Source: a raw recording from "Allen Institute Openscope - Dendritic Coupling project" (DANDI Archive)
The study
Awake, head-fixed mice, free to run on a wheel, were habituated to Gabor-patch sequences and natural movies whose patterns were violated in later sessions. A two-photon mesoscope imaged two depths of a visual area at once, to ask whether coupling between apical dendrites and cell bodies depends on how well visual input matches predictions.

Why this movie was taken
It is one excerpt of many recordings, not chosen for its content, and may be uneventful. Female mouse 698808 (Rbp4-Cre;Camk2a-tTA;Ai93, 118 days old), lateromedial visual area; GCaMP6f in layer 5 pyramidal neurons brightens as calcium rises with activity. Left: nominal depth 13 µm, aimed at apical dendrites. Right: 320 µm, aimed at cell bodies. Bright cells can ghost at the same spot in the other panel. Sequences (four 0.3 s Gabor images, 0.3 s blank, every 1.5 s) run throughout; pattern-violating ones at 7.8-13.5 and 37.9-40.6 s. Recorded running speed is about zero. The clip is 0-50.11 s, 160 frames, about 0.31 s apart, each averaging 3 raw frames (9.5 Hz), so fast events are blurred. Motion-corrected and denoised; fixed contrast set separately per panel, gamma 0.7. Scale not recorded; orientation may be rotated or mirrored.

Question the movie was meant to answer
Where and when does calcium signal change in each plane, and is any change related between planes or to regular versus pattern-violating sequences?

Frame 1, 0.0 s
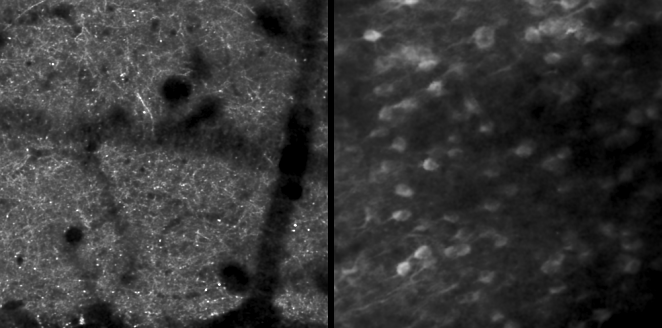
Layer 5 pyramidal neurons span these two planes. Their cell bodies lie in the deeper one and send apical dendrites up to branch as tufts near the brain surface, where, from other work, feedback from higher areas arrives in layer 1, while the soma and basal dendrites receive much of the local and feedforward drive. Somatic spikes can travel back up the trunk, and strong tuft input can trigger dendritic calcium spikes that promote bursting, so coupling can run both ways. The experiment asks whether it shifts when an image sequence breaks a learned pattern.

In the superficial plane, thin GCaMP6f-filled processes and bright puncta, probably dendrites crossing the plane plus spines or varicosities, form a dense mesh around unlabelled blood vessels. One short process stands out. In the deep plane, scattered somata show dim centres consistent with the indicator being excluded from the nucleus, and several give off oblique processes. No trunk can be followed from one plane to the other, so matching a tuft to its soma would have to rest on shared timing.

The mouse is still and regular sequences are running. Some somata are brighter than their neighbours, but one frame cannot separate recent firing from higher indicator expression; this is the baseline for later changes.

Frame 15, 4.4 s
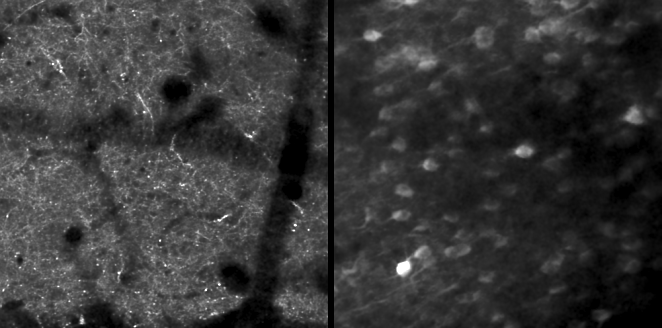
A few layer 5 neurons fire strongly while most neighbours stay near baseline, giving sparse activity during regular sequences. One lower-cluster soma begins to brighten at 3.5 s, peaks at 4.1 s and remains bright at 4.4 s with a process beside it lit, which suggests a burst; one small process at the edge of the superficial plane brightens with it. A cell near the lower edge brightens by 3.8 s and fades, and a mid-field soma jumps at 4.1 s. At 4.4 s a soma far to the side surges. Another soma, bright at the start, dims by 1.6 s, so its early brightness was at least partly recent activity.

In the superficial plane, several separate, beaded dendrite-like segments spread across the field start to rise at 4.1 s and are bright at 4.4 s. Their thin shapes argue against somatic ghosts. They may be branches of one tuft, or of several, reached by back-propagating spikes or a dendritic calcium spike. Their timing matches the far-side soma rather than the other two, making it the best candidate parent, although one coincidence proves nothing. A different superficial set had flickered at 0.6 s together with a short deep process. No violation has yet occurred.

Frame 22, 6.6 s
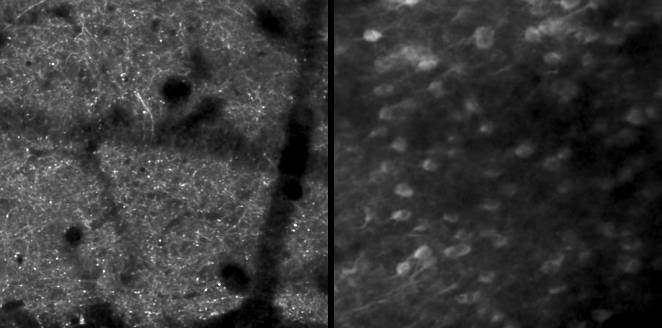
The active layer 5 neurons return toward baseline as calcium is pumped out or buffered and unbinds from GCaMP6f. The brightest soma declines steadily from its 4.1 s peak and its dimmer centre reappears by about 5 s. By 6.6 s it resembles its neighbours, consistent with a burst that has ended. The mid-field soma also fades, but the one far to the side keeps rising to about 5.0 s, so its spiking probably continued longer.

The beaded dendritic segments fade together, to about half by 5.0 s and mostly by 5.7 s. They peak before the far-side soma and fall ahead of it. Thin dendrites often clear calcium faster because of their high surface-to-volume ratio, although briefer dendritic activity would look similar. At 5.4 s a short deep process and a few other superficial segments brighten together, the same places that flickered at 0.6 s, so they may share a cell or an input. A different, arched superficial process brightens at 5.7 to 6.0 s and is nearly gone by 6.3 s, with no obvious new somatic transient. This could be a local dendritic event, or its soma may be out of view. The one long-standing bright process persists, favouring high indicator content. All of this precedes the first violation.

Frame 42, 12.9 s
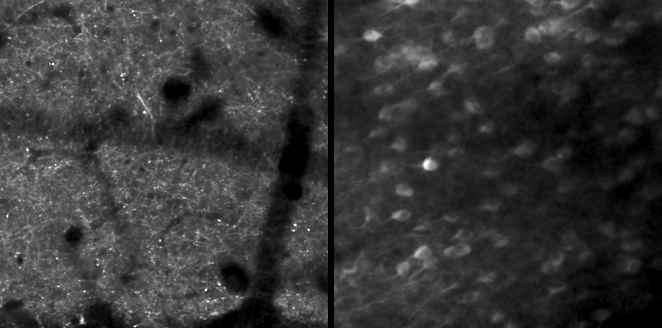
Layer 5 somata keep firing sparsely and at different times as the violating sequences run, but superficial dendrites light in coordinated, multi-site events. At 6.9 s, before any violation, scattered segments brighten together with two upper somata, one of them weakly. At 8.2 s, early in the first violating sequence, several separate superficial segments flare in the same frame as a short deep process, the same set as at 0.6 and 5.4 s; a branched process elsewhere and two edge somata are also active. At 9.5 s another set, two long thin processes and shorter ones, lights for under a second with almost no activity in the deep plane. Such events could be tuft-wide calcium spikes or back-propagating spikes from cells out of view.

Among somata, one in the lower cluster brightens slightly at 7.2 to 7.6 s, just before the first violation. At 10.7 s an elongated soma and a smaller one rise together. Another, quiet at 12.0 s, peaks at 12.6 s and is already fading at 12.9 s, a short burst.

In an earlier study of such sequences only the fourth image is replaced (PMC10860604). If that holds here, and the block is timed from its first image, the 8.2 s event came before any unexpected image. Nothing here can be assigned to prediction error.

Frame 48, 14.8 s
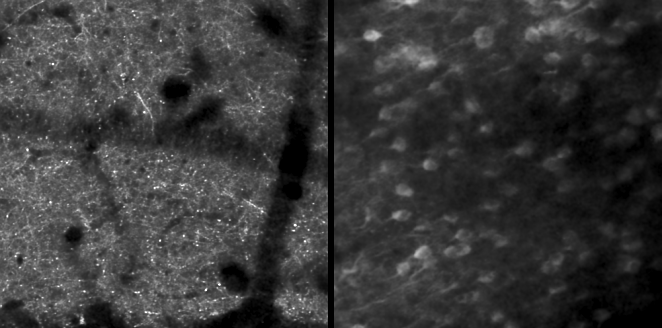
The layer 5 soma that peaked at 12.6 s returns toward baseline, losing most of its excess GCaMP6f signal by 13.6 s and little afterward. That rapid, then flattening decline fits a short burst followed by calcium clearance, with no sign of sustained firing.

Activity then appears in thin processes of both planes at once. At 14.2 s a short deep process beside an upper soma brightens abruptly, and in the same frame several separate superficial segments light, including a long beaded one; all weaken by 14.5 s. This is the set that was active at 5.4 and 8.2 s. The soma beside the deep process barely changes, so the process is probably a passing dendrite, and its repeated pairing with the segments makes one neuron, or a few strongly co-driven ones, likely. At 14.8 s a different superficial segment beside the large vessel brightens within one frame, with beads extending away from it. This could be a branch calcium event or a back-propagating spike from a soma out of view.

Both process events follow the violation block's end at 13.5 s, so dendritic activity does not require an ongoing violation, though a delayed effect cannot be excluded.

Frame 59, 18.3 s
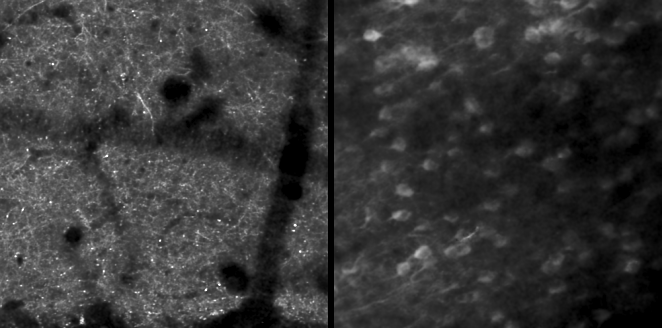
A paired set of dendrites now fires on three successive sequence cycles. The short deep process and the superficial segments seen together at 14.2 s light again at 15.8 and 17.3 s, each time for a frame or two. The 1.5 s spacing equals the sequence period, so visual drive by one part of each regular sequence is likely. No soma follows the same rhythm, so its cell body may lie outside the plane.

Elsewhere layer 5 somata fire one after another. A soma in the upper cluster flares at 15.1 to 15.4 s, keeping a dim centre as expected of cytosolic indicator, and is near baseline by 16.1 s. A nearby soma is bright from 15.8 through 16.4 s. Another in the opposite upper cluster rises at 16.4 s and peaks at 16.7 s, while a mid-field cell and its attached process brighten together at 17.0 s, suggesting calcium entry in the soma and proximal dendrite during spiking.

At 16.1 s many other superficial puncta and short segments brighten, one of the larger superficial events so far, and at 17.6 s a short process at the tissue edge. At 18.3 s a thin deep process beside a lower soma brightens without an obvious somatic rise. These sequences are regular, so violations are not required.

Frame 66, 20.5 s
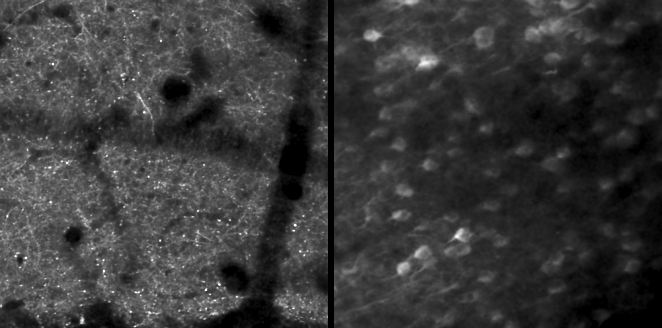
A layer 5 neuron in the lower cluster, the same cell that burst at 3.8 s, fires a strong burst under regular sequences. Its soma begins brightening at 18.6 s and at 18.9 s hides its dim centre, with fine processes visible around it, suggesting that calcium also entered its proximal dendrites. Those processes fade by 19.5 s, while the soma takes until about 20.5 s to approach baseline, consistent with faster clearance in thin branches. The soma almost touching it barely changes, so close neighbours need not fire together.

Activity then moves to other cells: an upper-cluster soma rises at 20.2 s, and a lower one with a short process jumps at 20.5 s. That cell lies beside the thin process lit at 18.3 s, which could be its own dendrite, although its soma showed no clear rise then.

Superficially, the small process at the field's edge that brightened with this cell at 3.8 s does so again at 18.9 s, and a short segment elsewhere lights at 19.5 s and fades over the next second. The first may be a distal branch of the bursting cell, but it is tiny, and no widespread tuft response accompanies the burst, so coupling between the planes remains unproven.

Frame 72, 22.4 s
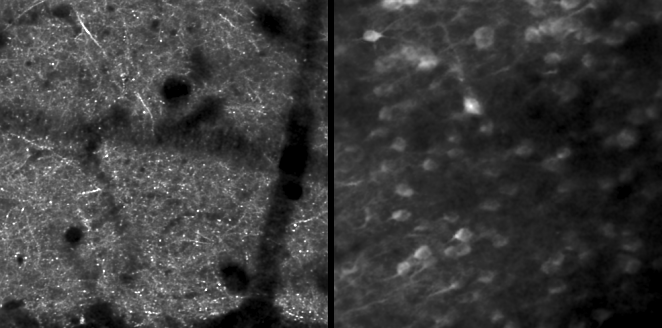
Layer 5 neurons keep firing in turn under regular sequences, while two separate sets of dendrites recur. At 21.7 s the long superficial segment and its companions light with the short deep process, on the same 1.5 s rhythm as at 14.2 to 17.3 s after a pause. At 22.1 s other segments light. At 22.4 to 22.7 s several widely separated ones join, including the two long thin processes that fired together at 9.5 s during the violations.

The lower-cluster soma active at 20.5 s stays bright through 20.8 s, fades, then brightens again at 22.1 s, suggesting repeated spiking. A small mid-field soma peaks at 21.1 s while the larger cell against it barely changes; an upper-cluster soma is active at 21.1 to 21.4 s, and one at the tissue edge at 22.1 s. At 22.4 s another soma, until then near baseline, surges within one frame together with a process leading away from it, probably a burst with calcium entering its dendrite.

That surge coincides with the 22.4 s segments, and back-propagating spikes or a dendritic calcium spike could link them. But the same soma stayed at baseline at 9.5 s when these segments fired, so it is not clearly their parent. One set has now been active both with and without violations.

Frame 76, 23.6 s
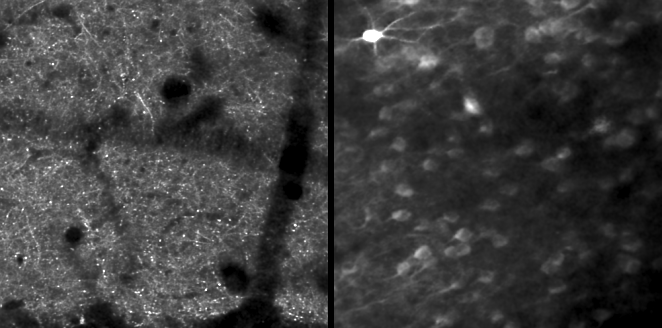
A second layer 5 neuron now fires what is probably the strongest burst so far, while the previous one recovers. The new cell, near the tissue edge, is moderately bright until 23.0 s, rises sharply at 23.3 s and saturates at 23.6 s. Several dendrites radiating from its soma light along their length by 23.6 s, probably basal or oblique branches invaded by back-propagating spikes.

The soma that surged at 22.4 s peaks at 22.7 s, then declines slowly, its process fading sooner. An upper-cluster soma also has a modest peak at 23.3 s.

Most of the superficial segments from 22.4 s persist at 22.7 s and are largely gone by 23.0 s. Their shared ending favours one cell or coordinated input, but does not identify the source. At 23.3 s the long superficial segment, its companions and the short deep process light again, one 1.5 s cycle after 21.7 s. They were following the sequence before this burst, so their timing does not tie them to it. No broad new superficial response accompanies the burst at 23.6 s. Back-propagation takes milliseconds, so this cell's tuft may be out of view or weakly engaged. Sequences remain regular.

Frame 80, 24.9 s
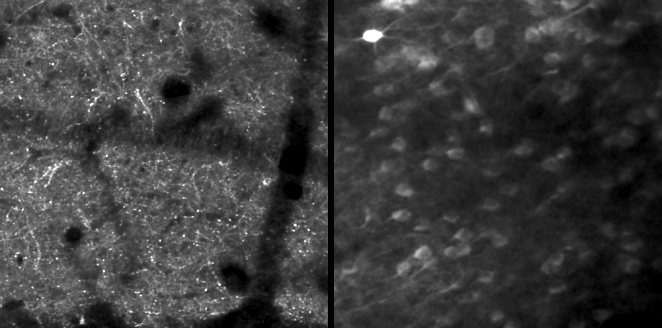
The strongly bursting layer 5 neuron is probably ending its burst. Its dendrites stay bright through 24.3 s, then dim and are mostly faint by 24.9 s, while its soma remains saturated, so any early somatic decline is hidden. This again fits faster calcium clearance in thin branches. The mid-field soma that surged at 22.4 s keeps fading.

At 24.9 s many separate, beaded dendrite-like segments brighten together in the most extensive superficial event so far. Many are the places that lit at 6.9 s, so a fixed set of branches has been recruited again; the persistent process also looks brighter, so it may carry activity as well as high indicator content. A small upper soma rises weakly at 24.9 s as it did at 6.9 s, but it also rose at 12.9 s without these segments, so any link is tentative. The set that follows the 1.5 s cycle rises weakly too. All of this comes more than a second after the edge burst began, too late for its first back-propagating spikes. Shared layer 1 input or several tufts could explain so wide an event. The diffuse superficial patch at 24.0 to 24.3 s matches the saturated soma's position, so it is probably its ghost. Sequences remain regular.

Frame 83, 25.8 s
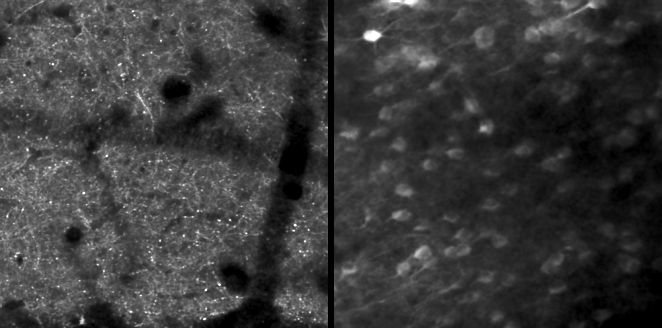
Several layer 5 neurons now fire almost together, while the tuft-like activity from 24.9 s dies away. At 25.2 s three widely separated somata brighten within one frame: a small mid-field cell, a neighbour with a tapering process, and one at the tissue edge. The neighbour fades first; the other two hold through 25.5 s and drop by 25.8 s, consistent with brief spiking of different durations. Their shared onset could reflect common input from the regular sequence or chance. Another edge soma then rises over 25.5 to 25.8 s, and an upper soma brightens with its process at 25.8 s. The earlier burster remains bright but has begun to shrink from saturation, so its calcium is probably clearing.

Superficially, the 24.9 s segments are still bright at 25.2 s, fall by more than half by 25.5 s and are largely gone by 25.8 s. A different thin segment beside the large vessel appears at 25.2 s, peaks at 25.5 s and is fading by 25.8 s. Its onset matches the somatic group, but no bright soma lies at its position, so it is probably a real dendrite, of unknown parentage.

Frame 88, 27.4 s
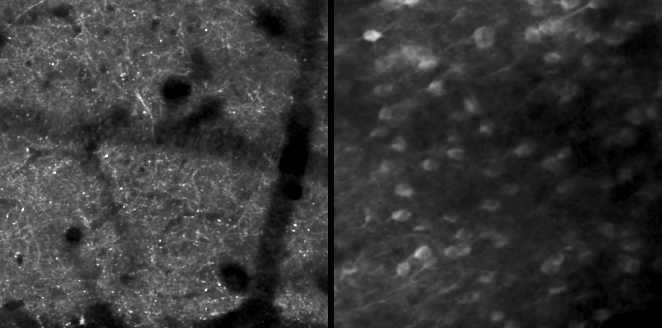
Layer 5 activity subsides after the near-synchronous somatic events, and the dendrites that follow the sequence cycle fire once more. At 26.2 to 26.5 s the long, curving, beaded superficial process lights along much of its length, together with its usual companions and the short deep process, and is mostly faded by 26.8 s. This is the fourth cycle in a row, after 21.7, 23.3 and, more weakly, 24.9 s. Recurring at one part of the regular sequence, it is probably a visually driven event in one neuron whose tuft branches and deeper dendrite are both in view while its soma is not. No soma surges with it.

The edge soma that rose at 25.5 to 25.8 s is nearly back to baseline by 26.2 s. The small mid-field soma and the upper soma with its process fade more gradually, consistent with brief spiking followed by calcium clearance. The strong burster from 23.6 s dims steadily and by 27.4 s is close to its level before the burst, which was already high, so most of its calcium load has cleared within four seconds. A neighbouring soma brightens modestly at 27.4 s, probably from a few new spikes. Sequences are regular, so neither plane needs a violation to be active.

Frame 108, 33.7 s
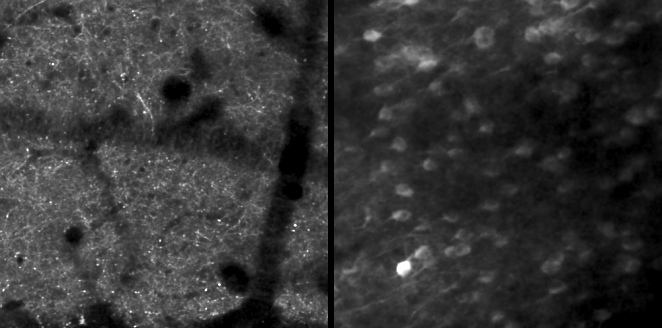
One layer 5 neuron in the lower cluster, the cell that burst at 3.8 and 18.6 s, now fires repeated bursts under regular sequences. Its soma is quiet at 27.4 s, and by 28.4 s its GCaMP6f signal hides the nucleus and fills fine nearby processes. It peaks at 28.7 to 29.0 s, falls by 30.6 s, rises again from 30.9 to 31.2 s, dips by 32.8 s and surges at 33.7 s. Each rise probably reflects new spiking. The onsets are 2.5 to 2.8 s apart, not multiples of the 1.5 s cycle, so the cell is not firing at one fixed point in the sequence. The touching soma does not follow these surges, suggesting cell-specific drive.

Other neurons fire more briefly: an elongated soma with its processes, an upper soma and an edge soma at 29.6 s, then an upper-cluster soma at 32.8 s.

Superficially, the sequence-following segments show only a weak event at 29.3 s. The small process at the field's edge brightens again with these bursts, so it may be a branch of the bursting cell, but no broad tuft response appears. A short segment and beads beyond the large vessel light at 32.8 s, between bursts, and are gone by 33.7 s; they coincide with the upper-cluster event.

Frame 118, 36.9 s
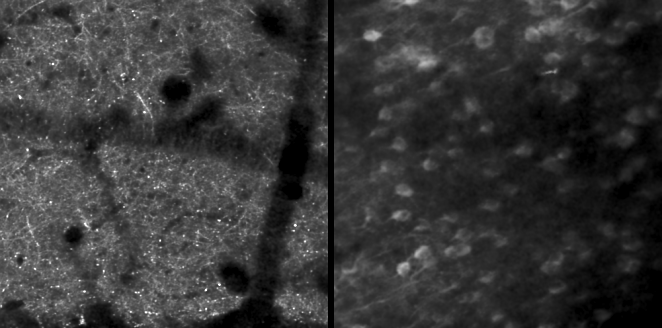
The lower-cluster layer 5 neuron ends its bout of repeated bursting. Its soma peaks at 34.0 s, dims from 34.4 s and drops clearly by 35.3 s. By 36.9 s it is close to its touching neighbour in brightness, which fits calcium clearance with no comparable new burst.

Meanwhile one soma and one set of superficial segments appear linked. The far-side soma that surged at 4.4 s fires again at 34.4 to 34.7 s, and the superficial puncta and segments that brighten in those same frames lie where segments lit with it at 4.4 s. They lie away from the soma's own position in the field, so they are not its ghost. Two matching coincidences, thirty seconds apart, make this soma and these branches likely parts of one neuron. An upper soma also fires at 35.3 s and is dim again by 35.9 s.

At 36.9 s the sequence-following set returns after weak or absent activity since 26.5 s: separate superficial segments, including thin processes near a small vessel, brighten with the short deep process while the soma beside that process barely changes. This multi-site activity begins before the second violation at 37.9 s, so that violation cannot have triggered it.

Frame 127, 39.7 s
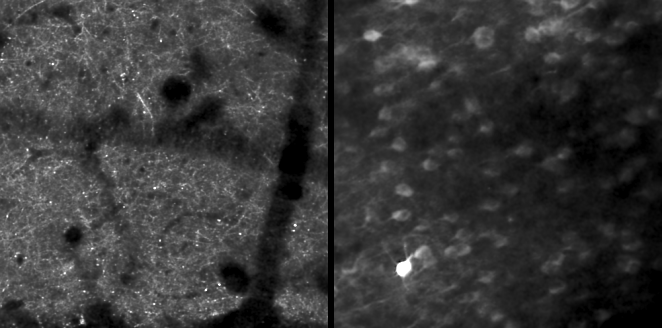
A lower-cluster layer 5 neuron, the one that burst repeatedly until 34.0 s, fires strongly again during the violation block. Its soma is quiet at 39.1 s, rises at 39.4 s and is saturated by 39.7 s, with several fine dendrites lit and its touching neighbour unchanged. It behaved similarly under regular sequences, so this need not be a prediction-error response. Only the small process at the superficial field's edge brightens with it.

Earlier, three deep-plane edge somata, one with its process, and a short superficial process are bright at 37.8 s, too close to the violation's onset to attribute to it. Most fade by 38.4 s, when a small mid-field soma fires briefly.

The sequence-following dendrites fire again. Their superficial segments, active at 36.9 s, are off at 37.8 s and light at 38.1 to 38.4 s with the same short deep process. Since the start of the clip these events have fallen in one narrow part of the 1.5 s cycle, so locking to the sequence is now well supported. The event comes early in the first violating sequence, as at 8.2 s. If violations replace only the fourth image, as in an earlier study (PMC10860604), it precedes the unexpected image. The set does not fire in the next violating sequence.

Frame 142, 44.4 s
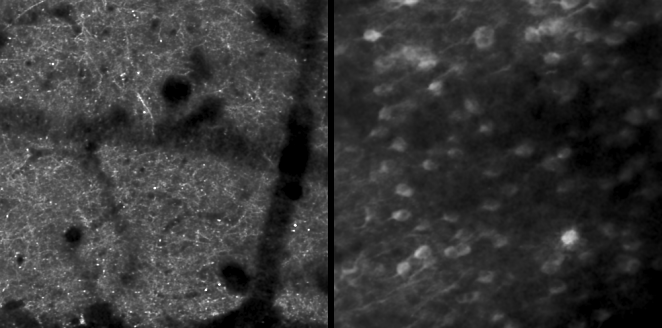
The lower-cluster layer 5 neuron ends its burst as the violation block closes. Its dendrites have mostly faded by 40.3 s while the soma is still bright. The soma then falls steeply by 41.3 s and is close to its touching neighbour by 42.2 s, so calcium clears without another comparable burst once regular sequences resume at 40.6 s. One such ending is no evidence that the violation drove the cell.

The far-side soma fires at 40.7 to 41.0 s, and several of the superficial segments that lit with it at 4.4 and 34.4 s brighten in the same frames, more weakly. All three of its clear surges have now recruited the same branches, which strongly suggests coupled soma and tuft in one neuron. This surge begins as the violation block ends, and the earlier ones came under regular sequences, so the coupling does not need a violation.

Other neurons then fire briefly: an upper-cluster soma at 42.2 to 42.5 s, when a few other superficial segments also flicker, and a smaller upper soma at 42.9 s that dims by 43.5 s and is modestly bright again at 44.4 s. At 44.4 s a soma barely visible before surges, with short, fine processes around it, so low resting signal did not mean an unresponsive cell. No broad superficial response accompanies that surge.

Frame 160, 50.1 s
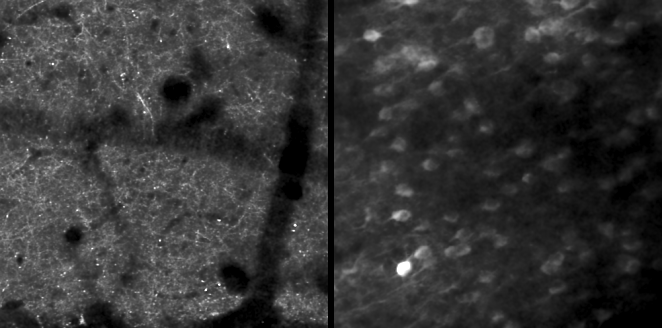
The lower-cluster layer 5 neuron, the same cell that fired repeatedly before and during the second violation block, bursts twice more under regular sequences. Its soma surges at 47.0 s, is much dimmer by 48.2 s, rises again from 49.5 s and saturates at 50.1 s, while its touching neighbour stays steady. Strong bursts with and without violations favour cell-specific drive or excitability over a prediction-error response, and its eight burst onsets in the clip scatter through the sequence cycle.

The sequence-following dendrites fire once more. At 48.5 to 48.8 s the long beaded superficial segment and its companions light with the short deep process, at the same part of the 1.5 s cycle as before. Since 38.4 s they had shown at most a faint event, so the drive is timed by the sequence but fails on many cycles.

The neuron that surged at 44.4 s has lost most of its signal by 45.4 s and nearly vanishes by 46.3 s. A small lower soma and its tapering process light at 48.2 s and fade by 49.2 s, consistent with spikes carrying calcium into the proximal dendrite; an upper soma fires at 48.5 s. A short superficial process lights at 50.1 s, and the tiny edge process brightens with the bursts, but neither burst visibly recruits a broad tuft response as the clip ends.

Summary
Layer 5 pyramidal neurons receive input near their somata and on apical tufts near the brain surface. Back-propagating spikes and dendritic calcium spikes can, from other work, couple these compartments. Here the somata fired sparsely and largely independently, through brief GCaMP6f rises followed by slower decay as calcium cleared. A few burst strongly. One near the tissue edge surged at 23.3 to 23.6 s with its radiating dendrites lit, and those branches faded before the soma. A lower-cluster cell burst eight times (peaks near 4.1, 18.9, 28.7, 31.2, 34.0, 39.7, 47.0 and 50.1 s), while the soma touching it stayed steady.

The superficial plane was active mainly as sets of separate segments lighting together, and several sets recurred: one at 9.5 and 22.4 s, one at 6.9 and 24.9 s, one at 4.4, 34.4 and 41.0 s, and one that fired fourteen times.

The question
Partly yes. First, one superficial set fires in the same frames as a short deep process (correlation 0.93) and at one narrow part of the 1.5 s sequence cycle (0.6, 5.4, 8.2, 14.2, 15.8, 17.3, 21.7, 23.3, 24.9, 26.5, 29.3, 36.9, 38.1 and 48.8 s). Second, a far-side soma's three clear surges all coincide with another set. These link the planes by timing, although no trunk can be traced. Many strong bursts (23.6, 33.7 s) still recruit no broad tuft response in view. Somatic onsets as a whole show no preferred point in the cycle.

No violation-specific effect appears. The sequence-following set fired in 12 of 27 regular cycles and 2 of 6 violating ones, each time early in the block's first violating sequence, and similar events occur under regular sequences. Six violating sequences and averaged frames cannot exclude weak, delayed or brief effects.

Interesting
First, the sequence-following set is probably one visually driven neuron whose tuft and deeper dendrite are in view. Confidence in the locking is high, in a single parent cell good: three days later, in the same mouse, the long superficial segment and deep process again light together, though only once in that clip. Beaded axons are possible. Sparse labelling and volumetric tracing would decide.

Second, the far-side soma and its three-time partner segments look like one coupled cell. Its smaller rises near 12.3 and 29.0 s show no such segments, as expected if weak somatic events fade on the way up; in primary visual cortex almost all tuft events appear in the soma, but about 40% of somatic events attenuate before the tuft (PMC6974354). Confidence is moderate with three events. Tracing this cell, or evoking its spikes, would test it.

Third, the lower-cluster neuron bursts repeatedly while its touching neighbour does not, with only a tiny superficial process following it. Selective input, intrinsic excitability, a different subtype or a tuft mostly out of view could explain this. I am confident of the contrast, not the cause. Patch recording or projection labelling of both cells would help.

